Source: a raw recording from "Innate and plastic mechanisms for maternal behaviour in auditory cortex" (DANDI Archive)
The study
The authors image calcium in excitatory or inhibitory neurons of the auditory cortex of female mice while playing tones, recorded pup distress calls and calls morphed to be faster or slower. Virgin females are co-housed with a mother and litter and tested for pup retrieval every 12 hours.

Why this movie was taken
It is one of many recordings made at stages around first retrieval, to compare responses to sounds as a female gains experience with pups. This virgin had just begun to retrieve. Prototypical calls (with the most common interval between syllables) were played; sound times are not stored, so no change can be tied to a particular call. One grey panel shows in vivo two-photon imaging of a calcium indicator (type not recorded) in excitatory neurons; a cell brightens as calcium rises with firing. The clip is raw frames 334-567 of 1220, 0.256 s apart, 0 to 59.14 s on the clip clock. It is a 3-frame running mean (0.8 s), lightly smoothed, with one fixed contrast, not motion-corrected. Brief events are blurred in time. Scale and depth are not recorded; the picture may be rotated or mirrored.

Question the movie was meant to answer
Do excitatory neurons in this field change their calcium signal while prototypical pup calls are played, and if so which cells and when?

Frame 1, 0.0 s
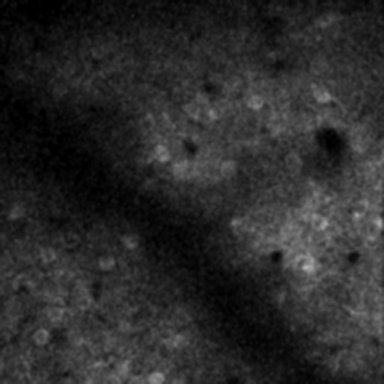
Excitatory neurons of the auditory cortex, presumably pyramidal cells in a superficial layer, carry a calcium indicator here and lie in a felt of labelled dendrites and axons, the neuropil. Sound reaches them through thalamic input and recurrent cortical connections. When a cell fires, voltage-gated channels admit calcium, and pumps and exchangers clear it over a second or so, so brightening reports recent spiking. Local inhibitory neurons, unlabelled here, shape which cells fire and when. The experiment asks which of these cells respond to pup calls in a virgin that has just begun retrieving, when call responses may be changing with experience.

Many somata appear as dim rings around darker centres, as expected when the indicator fills cytoplasm but stays out of the nucleus, which suggests intact, not overfilled cells. Blood vessels hold no indicator: the round dark holes are probably vessels cut across, and the broad dark diagonal band is probably the shadow of a large surface vessel, so silence there means little. The brightest soma sits between two small vessels, within brighter neuropil. One frame cannot separate higher calcium from stronger expression or better focus, so this serves as a reference, with no widespread strong activation evident.

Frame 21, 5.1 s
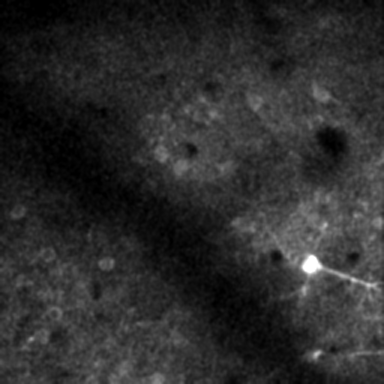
One neuron fires a strong burst while most of its neighbours stay near baseline. The bright soma between the two small vessels first brightens modestly at about 2.6 s, sinks back by 4.4 s, then surges within the next 0.7 s. Several of its processes light up with it, the thickest branching at its far end. Spikes probably travel back from the soma and open voltage-gated calcium channels along these dendrites, though synaptic or dendritic spikes could add calcium. The earlier rise was probably a few spikes and this one a longer train, but the soma is now saturated, so its peak cannot be measured.

A separate process and a bright spot near the shadow's lower end rise with this soma, both reaching half their height by 4.9 s. They could be branches of the same neuron re-entering the plane, or another neuron that shares its input. Across the shadow, a short neurite flashed at 2.6 s and had almost gone by 3.3 s. Such sparse firing fits auditory cortex, where in awake rats sounds drive fewer than 5% of neurons strongly at any instant (PMC2214813); it could be call-evoked or spontaneous.

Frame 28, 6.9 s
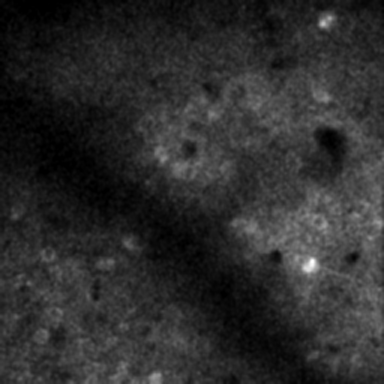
The neuron between the two vessels stops its strong burst and clears calcium, while a second cell far across the field becomes active. The first soma stays saturated through 5.4 s. By 6.1 s its dendrites have mostly faded, leaving a thin trace of the thickest one, but the soma is still bright at 6.9 s. Thin processes have more membrane per volume, so pumps and exchangers probably empty them faster. The tissue also seems to move slightly in depth, since other cell outlines and the large vessel's shape change too, so part of the dendrites' loss may be defocus. The separate process near the shadow's lower end fades as well.

The second cell, near the field edge beyond the large vessel, appears at 5.4 s, strengthens to about 6.1 s, then dims. It began as the first cell was ending, which suggests staggered firing rather than one synchronous volley. A soma emerging across the shadow by 6.1 s is weaker evidence, as it may only have moved into focus.

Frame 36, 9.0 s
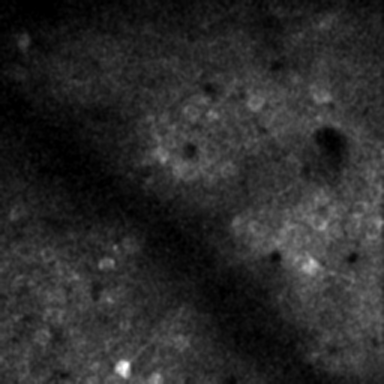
Three neurons become active in close succession while both earlier cells decay, so firing keeps passing among a few scattered cells. A soma near the field's far corner, on the large vessel's side of the shadow, rises faintly at 7.2 s, is bright by 7.7 s with a short process, then fades. A soma on the near side of the large vessel rises with it, peaks near 7.5 s and is back to background by 9.0 s, as after a few spikes. Across the shadow, a triangular soma appears at 7.7 s, brightens sharply by 7.9 s and is still bright at 9.0 s; its straight dendrite points toward the shadow, a shape that fits a pyramidal cell. Its larger, longer signal probably reflects more spikes. The first two start together and the triangular cell about half a second later; shared input, perhaps a call, or coincidence could explain this.

The second cell is nearly back to background, and the first soma has dimmed. Ring-shaped outlines sharpen around the first soma and near the large vessel by 9.0 s, so slight movement in depth probably contributes; these rings are not good evidence of firing.

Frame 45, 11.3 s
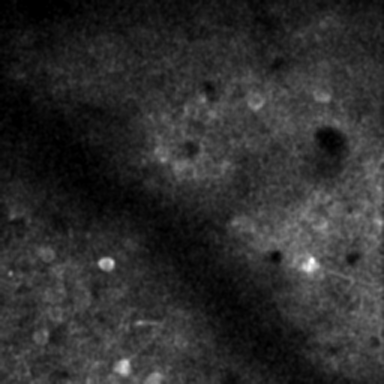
Three neurons fire in this interval, two of them for a second time. The first cell, between the two small vessels, had been clearing calcium but brightens again from about 10.5 s. Its thin, branching process then re-emerges and is clear by 10.8 s, so spikes probably carried calcium back into the dendrite. This burst looks weaker than the one at 5.1 s, since fewer processes light up.

The triangular cell fires almost in step with it. It dims until 10.2 s, climbs from 10.5 s to a smaller second peak at 11.0 s and then falls again, so new spikes arrived before the first burst's calcium had cleared. Shared input could drive both cells, though one near-coincidence is weak evidence.

Across the shadow, an oval soma that had stayed dim through 10.8 s brightens sharply by 11.3 s. Its ring-shaped neighbours barely change, so new spiking explains this better than focus. A short neurite and a small bright spot on the same side appear in the same half-second, perhaps parts of other cells; a slight depth shift could contribute. The far-corner cell is back near background.

Repeated firing could reflect successive calls or the cells' own ongoing activity.

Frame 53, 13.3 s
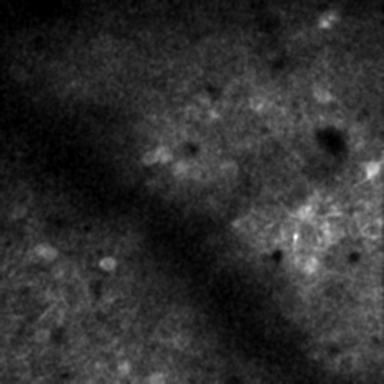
Activity moves to the far side of the field, then spreads into the neuropil between the first cell and the large vessel. A soma at the field edge beside the large vessel, not seen active before, emerges at 11.5 s and is bright with a tapering process by 12.0 s. It stays bright through 13.3 s, suggesting continued spiking, slow clearance or both. Between 12.5 and 13.1 s the second cell, farther beyond that vessel, brightens again, while a patch of fine processes and one intense neurite light up. The processes converge on a soma-sized patch that brightens with them, from 12.8 s, so they are probably dendrites of that neuron, filled as it fires. The first soma meanwhile stays well below its earlier peak, so it is an unlikely source.

The oval cell, the triangular cell and a short neurite all fade between 11.3 and 12.3 s. The background texture also changes on both sides of the shadow, slowly from 11 s and fast after 12.5 s, so the tissue moves in depth. That could help expose the mesh and explain the ring-shaped cell that appears at 12.0 s and fades after 12.5 s.

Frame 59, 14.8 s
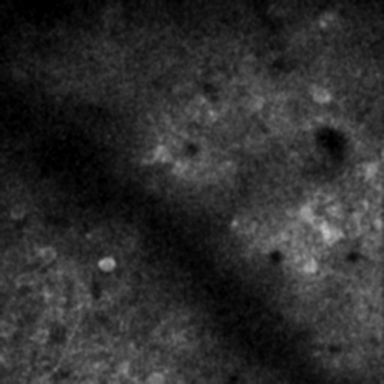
The burst of activity in the neuropil subsides, leaving a few somata bright. Between the first cell and the large vessel, the intense neurite weakens by 13.8 s and is almost lost by 14.3 s, and the fine processes around it give way to a diffuse glow while the soma they converge on dims more slowly. Calcium clearance from thin processes probably explains part of this. The background texture on both sides of the shadow also shifts, most at 13.6 s and back by about 15 s, so a depth shift probably blurred the mesh too.

Next to that soma and nearer the first cell, an angular soma that had been rising slowly peaks near 13.8 s and remains distinct at 14.8 s. New spiking is possible, but movement into focus could produce the same change. The edge soma beside the large vessel loses its process by 14.1 s, then dims steadily; the second cell also fades from 13.6 s, as expected if both have stopped firing strongly.

Across the shadow, the oval cell brightens again from 13.3 to 14.1 s, probably with new spikes, and fades only slowly afterwards. A long thin process appears faintly there by 14.6 s, while a nearby soma becomes ring-like, again suggesting changed focus.

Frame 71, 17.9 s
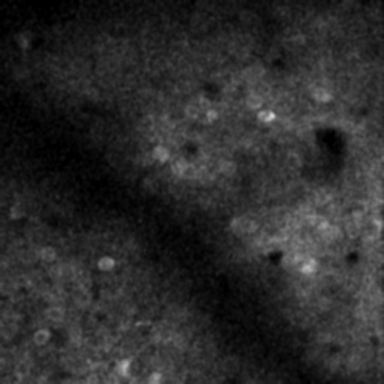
The local bout of activity winds down for about two seconds, then firing restarts elsewhere in a few scattered cells. Between the first cell and the large vessel, the angular soma, its neighbour in the mesh and the surrounding neuropil dim progressively, and by 16.9 s neither soma stands out much. The plane had already returned by about 15 s, while this decline continues, so it fits calcium being pumped out after firing and makes real spiking somewhat more likely for both. The edge soma beside the large vessel is lost into background by about 15.9 s, and the second cell fades too.

The soma on the near side of the large vessel that fired near 7.5 s appears again at about 17.2 s and peaks by 17.9 s, while the neighbouring somata change little, so new spiking is the best explanation. Across the shadow, the triangular cell brightens modestly from 17.7 s, probably a short burst, and a short neurite appears from 17.4 s. The far-corner cell also begins a weak rise. Their near-coincidence could reflect shared input, possibly a call, or chance. The first cell shows no comparable new burst.

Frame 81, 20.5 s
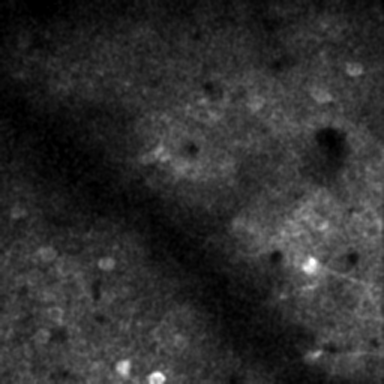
Several neurons that fired earlier become active again within about 1.5 s, so this field seems to reuse a small set of excitable cells. The triangular cell dims until 18.7 s, then bursts by 19.2 s; its straight dendrite toward the shadow lights up with it, probably through back-propagating spikes. It peaks around 19.7 s and has dimmed by 20.5 s. The first cell follows, rising at 19.2 s and becoming very bright by 20.0 s, with calcium again filling its thick dendrite out to the branch. The process and bright spot near the shadow's lower end brighten with it, as in its burst at 5.1 s. That makes them more likely to be its own branches, or a cell sharing its input.

From 20.0 s a soma between the large vessel and the second cell also appears and strengthens by 20.5 s; the far-corner cell is only faintly raised. A rounded soma beside the triangular cell jumps in the last half-second. Shared input, perhaps a call, could recruit them, but the staggered onsets and changed order since the first bout do not establish this. The soma near the large vessel fades by 19.2 s, consistent with a brief burst.

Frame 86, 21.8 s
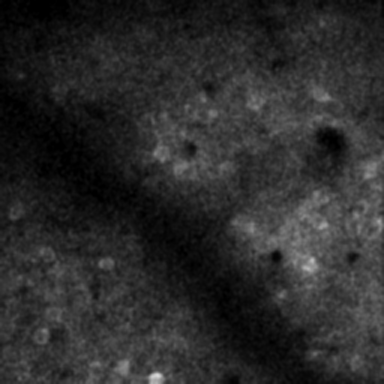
The second bout passes from somata to fine processes and then subsides. The first cell is past its peak: its thick dendrite is nearly lost by 21.0 s and its soma dims steadily, as expected when calcium clearance outpaces new entry. The process and spot near the shadow's lower end fade with it. Meanwhile, a short process just below the first cell and a bright spot closer to the shadow strengthen together, peak around 21.0-21.2 s and nearly vanish by 21.8 s. They rise while the first soma falls, so they probably belong to another neuron.

Fine processes between the first cell and the large vessel also light up at 20.7-21.0 s, then blur into a diffuse glow. The intense neurite and the soma at the centre of the mesh seen near 13 s do not stand out this time, so these are probably other fibres; a slight depth shift could also reveal them.

The soma that appeared between the large vessel and the second cell fades by 21.2 s and the triangular cell dims, while its rounded neighbour stays bright, suggesting longer firing. The field-edge soma beside the large vessel, active near 12 s, brightens weakly again from 21.2 s.

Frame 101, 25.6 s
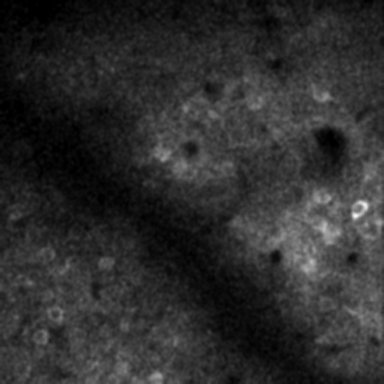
The field falls quiet for about two seconds, then one neuron that had been nearly silent fires strongly. Its soma lies near the field edge, below the large vessel and above the smaller vessel. Only a faint outline there through 24.8 s, it is distinct by 25.1 s and is the brightest cell by 25.6 s. The background texture hardly changes during this rise, so a spike train explains it better than a depth shift. Calcium-bound indicator lights its cytoplasm around a dark nucleus, so this ring, unlike the earlier ones, is good evidence of firing. It appears to be the ring-shaped cell that showed weakly at 12 s.

The angular soma beside the first cell brightens at the same time, with the plane still, so it probably fires too. Another soma or clump of neuropil nearby and the edge soma beside the large vessel brighten modestly, and a thin process farther away appears by 25.1 s. Shared input could link them, although ring-shaped cells across the shadow also sharpen slightly.

During the lull, the triangular cell's rounded neighbour dims steadily as calcium clears, and the edge soma beside the large vessel fades. The first cell shows no new burst.

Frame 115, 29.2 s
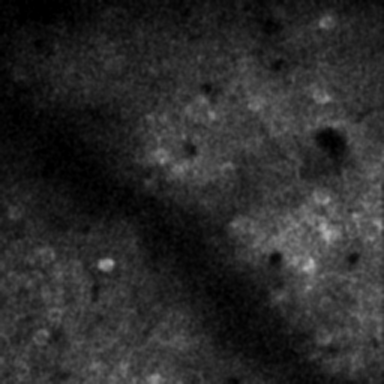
Firing again passes through cells active earlier, over about two seconds. The second cell, beyond the large vessel, appears by 26.1 s, peaks at 26.6-26.9 s and then decays slowly as calcium is cleared. As it fades, the angular soma beside the first cell, already raised since 25.6 s, climbs further, and across the shadow the oval cell rises by 27.4 s; both peak near 27.9 s. The oval cell's neighbours barely change, so it probably fired, and it still holds calcium at 29.2 s.

The short process below the first cell and the bright spot closer to the shadow also flash together at 27.4 s, as they did near 21 s, while the first cell shows no burst. This strengthens the case for another neuron or shared input. A thin process below the first cell is clearest at 28.7 s, its source uncertain.

The ring-shaped cell near the field edge loses most of its signal between 25.6 and 26.4 s, faster than other somata clear calcium. The background texture shifts on both sides of the shadow from 26.1 s, most at 26.9 s, so a depth shift probably hastened its fading, although its rise came before that shift.

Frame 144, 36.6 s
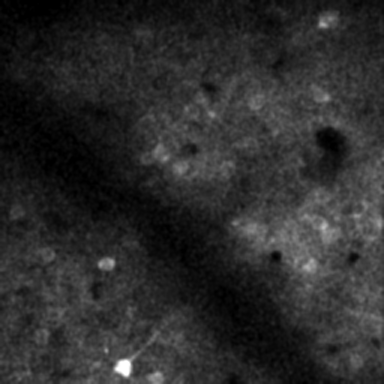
Several previously active cells fire again in turn, ending with a strong burst in the triangular cell. The triangular cell's rounded neighbour brightens from 30.0 s, and the oval cell, which still held calcium at 29.2 s, climbs well above that level by 30.5 s, so both probably fired new spikes. The second cell, beyond the large vessel, follows by 31.2 s. All three dim by 32.8 s; the oval and second cells rise again by 34.1 s, while the rounded neighbour does not. A soma beside a small vessel, on the large vessel's side of the shadow, fires at 33.0-33.5 s, together with the second cell, and is already fading by 34.1 s.

The triangular cell, inconspicuous at 34.1 s, is intensely bright by 35.3 s, with its straight dendrite and finer processes filled. The dendrite fades by 36.1 s, then refills by 36.6 s as the soma brightens again, so a second burst probably followed about a second after the first; the finer processes do not return. A short neurite across the shadow flashes between them, at 35.8 s. The first cell itself shows no clear burst, so the pairings vary between bouts, which argues against one fixed response to every call. A ring-shaped cell sharpening near 32 s may only reflect focus.

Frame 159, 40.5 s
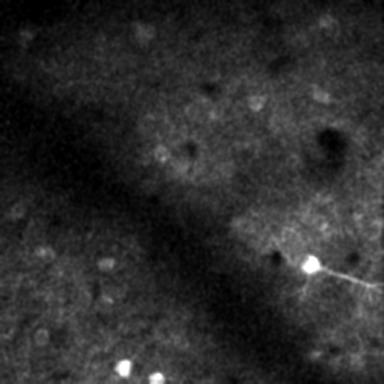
The first cell ends almost 20 seconds without a strong burst. Its fine processes and thick dendrite are already visible at 39.9 s, while the soma is only modestly bright; by 40.5 s the soma saturates and calcium fills the dendrite to its branch. Synaptic or dendritic spikes could have added calcium early, but frame averaging hides whether dendrite or soma led. The triangular cell's rounded neighbour rises from 37.6 s and jumps again at 39.4 s, about half a second before the first cell. Near 20 s it rose after the first cell, so shared input is possible but the order is not fixed.

Before this, the second cell peaks at 37.4 s and decays. Two adjacent somata near the large vessel then light in turn, one by 37.9 s and the other by 39.2 s, the second with long thin processes; each outlasts one frame, so brief spiking is likely. The far-corner cell fires at 38.4 s, and a large dim soma near that end of the field at 39.4 s.

The triangular cell's dendrite vanishes by 37.9 s and returns at 38.4 s. A further burst could explain this, but the oval cell and a small nearby spot recover simultaneously, so shared input or refocusing may contribute. Its soma remains bright, through further spiking or slow clearance.

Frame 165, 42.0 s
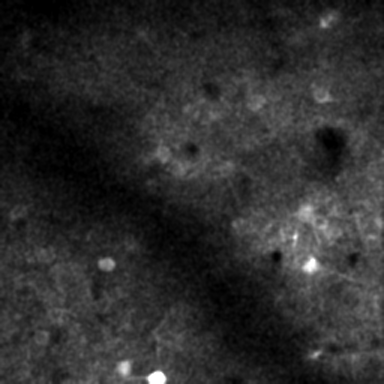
The first cell stops its strong burst and begins clearing calcium, while activity rises in the tissue between it and the large vessel. Its thick dendrite holds up to about 41.0 s, then thins to a trace by 42.0 s as the soma dims more slowly, as in its first burst. From 41.5 s the same short, intense neurite seen near 13 s lights up again, with fine processes and the soma at their centre. Neurite and soma rise together a second time, which supports one neuron filling its own dendrites. Both appearances came about two seconds after a first-cell burst began, so a local sequence is possible; but a slight depth shift at 41.5 s could help expose the mesh.

The process and bright spot near the shadow's lower end rise about half a second after the first soma and peak near 41.2 s, their third flash with a strong burst of that cell. They did not light in its weaker burst near 11 s, so they may be branches that fill only when it fires hard. Across the shadow, the triangular cell dims steadily while its rounded neighbour brightens from 41.2 s and shows a thin process, probably renewed firing. The second cell also brightens modestly. The oval cell becomes clearer as nearby spots vanish, so focus may contribute there.

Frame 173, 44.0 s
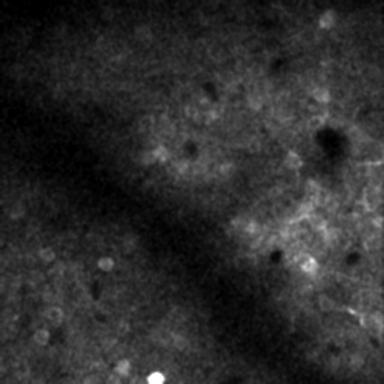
The first cell keeps clearing calcium while the triangular cell's rounded neighbour goes on firing. The first soma falls from 42.0 s, and by 43.8-44.0 s it is a ring around a darker nucleus, dimmer but still well above rest; the loss of saturation probably uncovers the nucleus, though a depth shift could help. The intense neurite in the mesh beside it is nearly gone by 42.8 s, leaving a diffuse glow and a dimming soma at its centre. The process and bright spot near the shadow's lower end also fade.

The rounded neighbour stays saturated, and a thin process rising from its vicinity is clear at 42.2-42.8 s, then lost by 43.3 s. This probably reflects dendritic calcium from a burst, with the soma clearing more slowly. The triangular cell dims further. The oval cell brightens slightly until 42.8 s before falling, and the second cell makes a small new rise near 43.5 s, so weak firing continues in scattered cells.

By 43.8 s, two new neurites, one beside the large vessel and one beyond the first cell, appear with a soma near that vessel. They could be newly active, but vessel outlines change and rings across the shadow have sharpened, so refocusing may reveal them.

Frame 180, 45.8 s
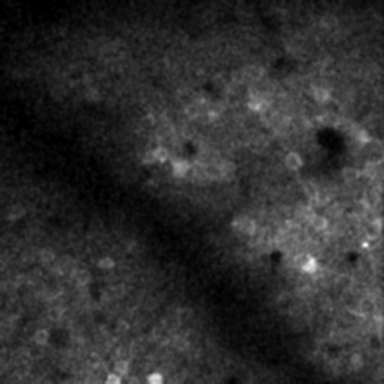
The mesh beside the first cell falls quiet as several scattered somata become active, so firing moves on again. Between the first cell and the large vessel, fine processes dissolve into a diffuse glow by about 45.1 s, and the neurites beside that vessel and beyond the first cell fade with them. The second cell, beyond the large vessel, is almost lost by then too. Ring-shaped cells across the shadow also weaken, so a depth shift probably adds to calcium clearance.

A soma beside a small vessel on the large vessel's side of the shadow rises by 45.1 s and peaks around 45.3-45.6 s. A cell or process bordering the large vessel peaks with it, and another soma between that vessel and the smaller ones begins a modest rise; new spiking is likely for the first, but refocusing may help reveal the others.

Across the shadow, the rounded neighbour finally begins to dim while a soma at the field edge, close beside the triangular cell, emerges at 45.6 s. A very bright spot appears simultaneously near the small vessel on the far side of the first cell, perhaps an active dendrite cut across. The first cell brightens only modestly.

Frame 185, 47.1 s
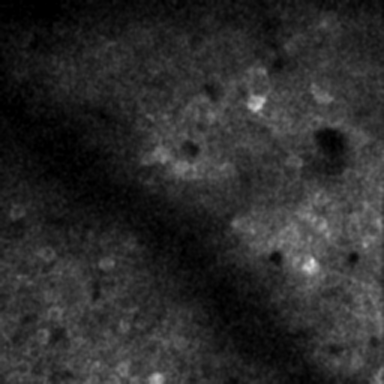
A soma between the large vessel and the smaller vessels farther from the shadow turns modest activity into a stronger burst. It brightens sharply by 46.3 s, peaks around 46.6-46.9 s and has lost about a third of its rise by 47.1 s, so calcium is already being cleared. The outline of a second soma emerges right beside it, and a small soma farther out brightens briefly at 46.3 s; both could be weakly active or brought into focus. The burst itself starts before a ring-shaped cell near the large vessel fades from 46.6 s, so a spike train explains it better than refocusing.

The bright spot by the small vessel near the first cell stays intense through 46.3 s, when a thin process becomes visible near it, then shrinks and nearly vanishes by 47.1 s. This supports an active neurite whose calcium is clearing, although the ring-shaped cell's loss and clearer rings across the shadow suggest that depth also changed.

Across the shadow, the two bright edge somata part ways: the one beside the triangular cell is nearly lost by 46.9 s, while the rounded one dims slowly. The first cell shows no new burst, so this cell's firing does not depend on it.

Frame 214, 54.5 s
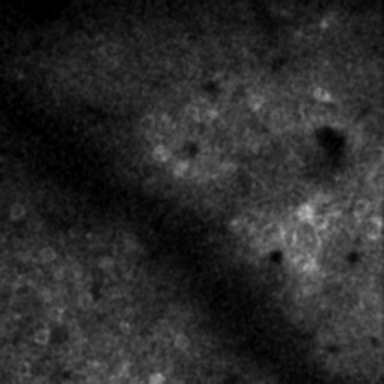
Scattered activity makes one more bout, decays into a lull of a few seconds, and then the mesh beside the first cell becomes active. Between 47.6 and 48.4 s, several neurons rise almost together: the second cell, the triangular cell's rounded neighbour and, more weakly, the oval cell, the triangular cell and a soma near the large vessel. Shared input, perhaps a call, is possible, though chance coincidence remains. The second cell fades steadily to near background by 52.0 s. The rounded soma stays saturated to about 50.2 s and then dims, suggesting a longer spike train. The soma that burst near 46.6 s holds a plateau near 47.9 s, perhaps a few more spikes, before decaying. The first cell brightens modestly from 47.4 s, holds until about 49 s and is back to rest by 52 s.

By 54.5 s, the soma at the centre of the mesh is bright above a lattice of curved processes reaching the first cell, while the angular soma beside it stays dim. Its brightening fits new spiking, though the sharper rings nearby suggest that refocusing helps reveal the lattice. The first cell stays at rest, so the mesh does not need a strong burst from it, which weakens the idea of a fixed local sequence.

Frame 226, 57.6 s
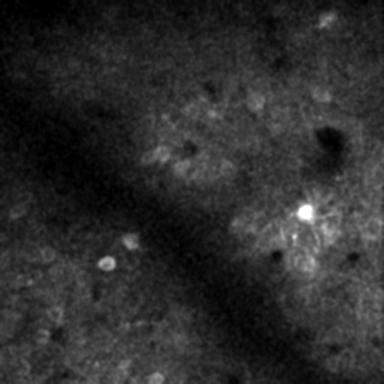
The soma at the centre of the mesh turns its modest rise into the field's strongest current burst. It saturates by 55.0 s, when curved processes below it, a side branch and the same bright spot seen near 13 and 42 s light up together. This suggests the mesh is largely this neuron's own dendritic tree, filled by back-propagating spikes or synaptic input. The dendrites fade by 56.1 s while the soma stays bright, then partly return at 57.6 s. The background texture shifts on both sides of the shadow, most at 56.3-56.6 s, and recovers with them, so defocus explains much of this; the soma also climbs above its first peak by 57.6 s, so renewed spiking is likely too. The first cell shows no comparable burst, and the angular soma rises only modestly from 57 s.

Across the shadow, a soma with a short process toward it, the one that showed weakly near 6 s rather than the triangular cell, surges at 55.0 s, peaks at 55.6 s and decays. As it dims, the oval soma beside it rises at 57.1 s and is brighter at 57.6 s, so they fire in turn. The second cell appears by 56.1 s, peaks near 56.6 s and fades. The shared 55.0 s onset could reflect common input, perhaps a call, but the later ones are staggered.

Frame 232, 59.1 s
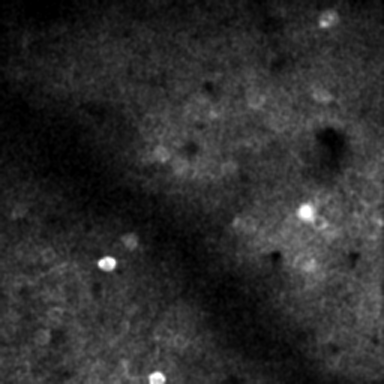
The mesh neuron's burst winds down as three scattered neurons brighten, so activity passes on again. Its dendrites stay lit through 58.1 s, then fade and are lost by 58.6 s, while the soma stays bright. That fits faster calcium clearance from thin processes, but rings across the shadow also weaken and a small ring-shaped cell emerges beside the soma, so a depth shift may contribute. The angular soma fades as well.

The oval cell dims slightly until 58.6 s, then jumps by 58.9 s: a second spike train on top of calcium left from its earlier rise. The second cell strengthens at 58.9-59.1 s, and the rounded edge soma across the shadow surges at 59.1 s. Their near-coincidence suggests shared input, perhaps a call, though chance remains possible. The soma beside the oval cell that surged at 55.0 s keeps fading, so it is not recruited, and the triangular cell stays at rest.

Over the clip, a small set of neurons fires repeatedly in changing combinations; without sound times, call responses cannot be separated from spontaneous activity.

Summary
Excitatory neurons in this auditory cortex field fire sparsely, in short bursts passed among a small set of cells. Spikes admit calcium through voltage-gated channels; pumps and exchangers then clear it, so somata brighten quickly and fade over seconds. The first cell, between the two small vessels, bursts strongly near 5, 20 and 40 s, and more weakly near 11 s. The triangular cell fires near 8, 11, 20 and 35 to 39 s. The oval cell, the second cell and the rounded edge soma also fire repeatedly. The soma at the centre of the mesh, between the first cell and the large vessel, is the strongest late responder, bursting from 55 s after weaker activity near 13 and 42 s; the mesh is probably its own dendrites. In the largest bursts, dendrites fill too, probably by back-propagating spikes, and usually empty before the soma. Lulls near 24 and 53 s separate busier periods. Most cells stay near baseline. Pairings change between bouts, so the field shows no fixed sequence. Small depth shifts, clearest near 13.6, 27, 41.5 and 56 s, make rings and neurites come and go, so changes at those times are weaker evidence of firing.

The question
The movie answers this partly. It shows that some excitatory neurons change their calcium signal during the call run, and which ones: the first cell (5.1, 20.5, 40.5 s), triangular cell (8.4, 11.0, 19.7, 35.6, 38.4 s), oval cell (11.5, 27.9, 30.7, 59.1 s), second cell (6.1, 26.9, 33.8, 37.4, 48.4 s), rounded edge soma (20.7, 31.0, 39.9, 42 to 45, 48.4 to 50, 59.1 s), mesh soma (55.0 s), the soma beside the oval cell (55.6 s), the edge soma beside the large vessel (12 to 14 s) and two somata nearer that vessel (7.5, 17.9 and 38.1 s; 39.4 and 46.8 s). The ring at 25.6 s counts too: it rose while the plane was still, and focus shifted only as it faded. The movie cannot show that calls caused any of this, since sound times are missing and there is no silent comparison. Two other recordings of the same field, with mixed calls and, before retrieval began, pitch-shifted calls, also show the oval, second and rounded cells active, while the triangular cell stays quiet, so activity in these cells is not unique to this sound set. The movie also cannot show an effect of retrieval experience.

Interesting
1. The same few neurons recur with changing partners. The first cell and rounded soma brighten within a second of each other around 20 and 40 s, but in opposite order, and their overall match is no better than chance alignments can give. This could mean excitable cells recruited by varying input. I am confident of the recurrence, and doubtful of coupling between these two. Motion-corrected traces, aligned to calls and silence and compared with shuffled data, would test it.

2. Two sets of processes near the shadow behave differently. A process and bright spot at its lower end flash with each strong first-cell burst (5, 20 and 41 s) but not with the weaker one at 11 s; their traces correlate at 0.82, against at most 0.36 after time shifts. They may be branches of that cell that fill only during strong bursts, since in layer 2/3 pyramidal cells some branches admit little calcium with back-propagating spikes (PMC8979587), or a partner cell. A short process and spot just below the first cell flash together at 21 and 27.4 s, without a matching first-cell burst at 27.4 s, so they probably belong to another neuron. Confidence is high that both sets are active, low about their sources. Fast multi-plane imaging with sparse labelling would tell.

3. The oval and rounded somata look filled rather than ring-shaped, even at their dimmest, whereas quiet neighbours are brighter at the rim than the centre. Indicator may have entered their nuclei, which could alter calcium handling, or the plane may miss the nucleus. Confidence is low. A z-stack with a nuclear marker would decide.

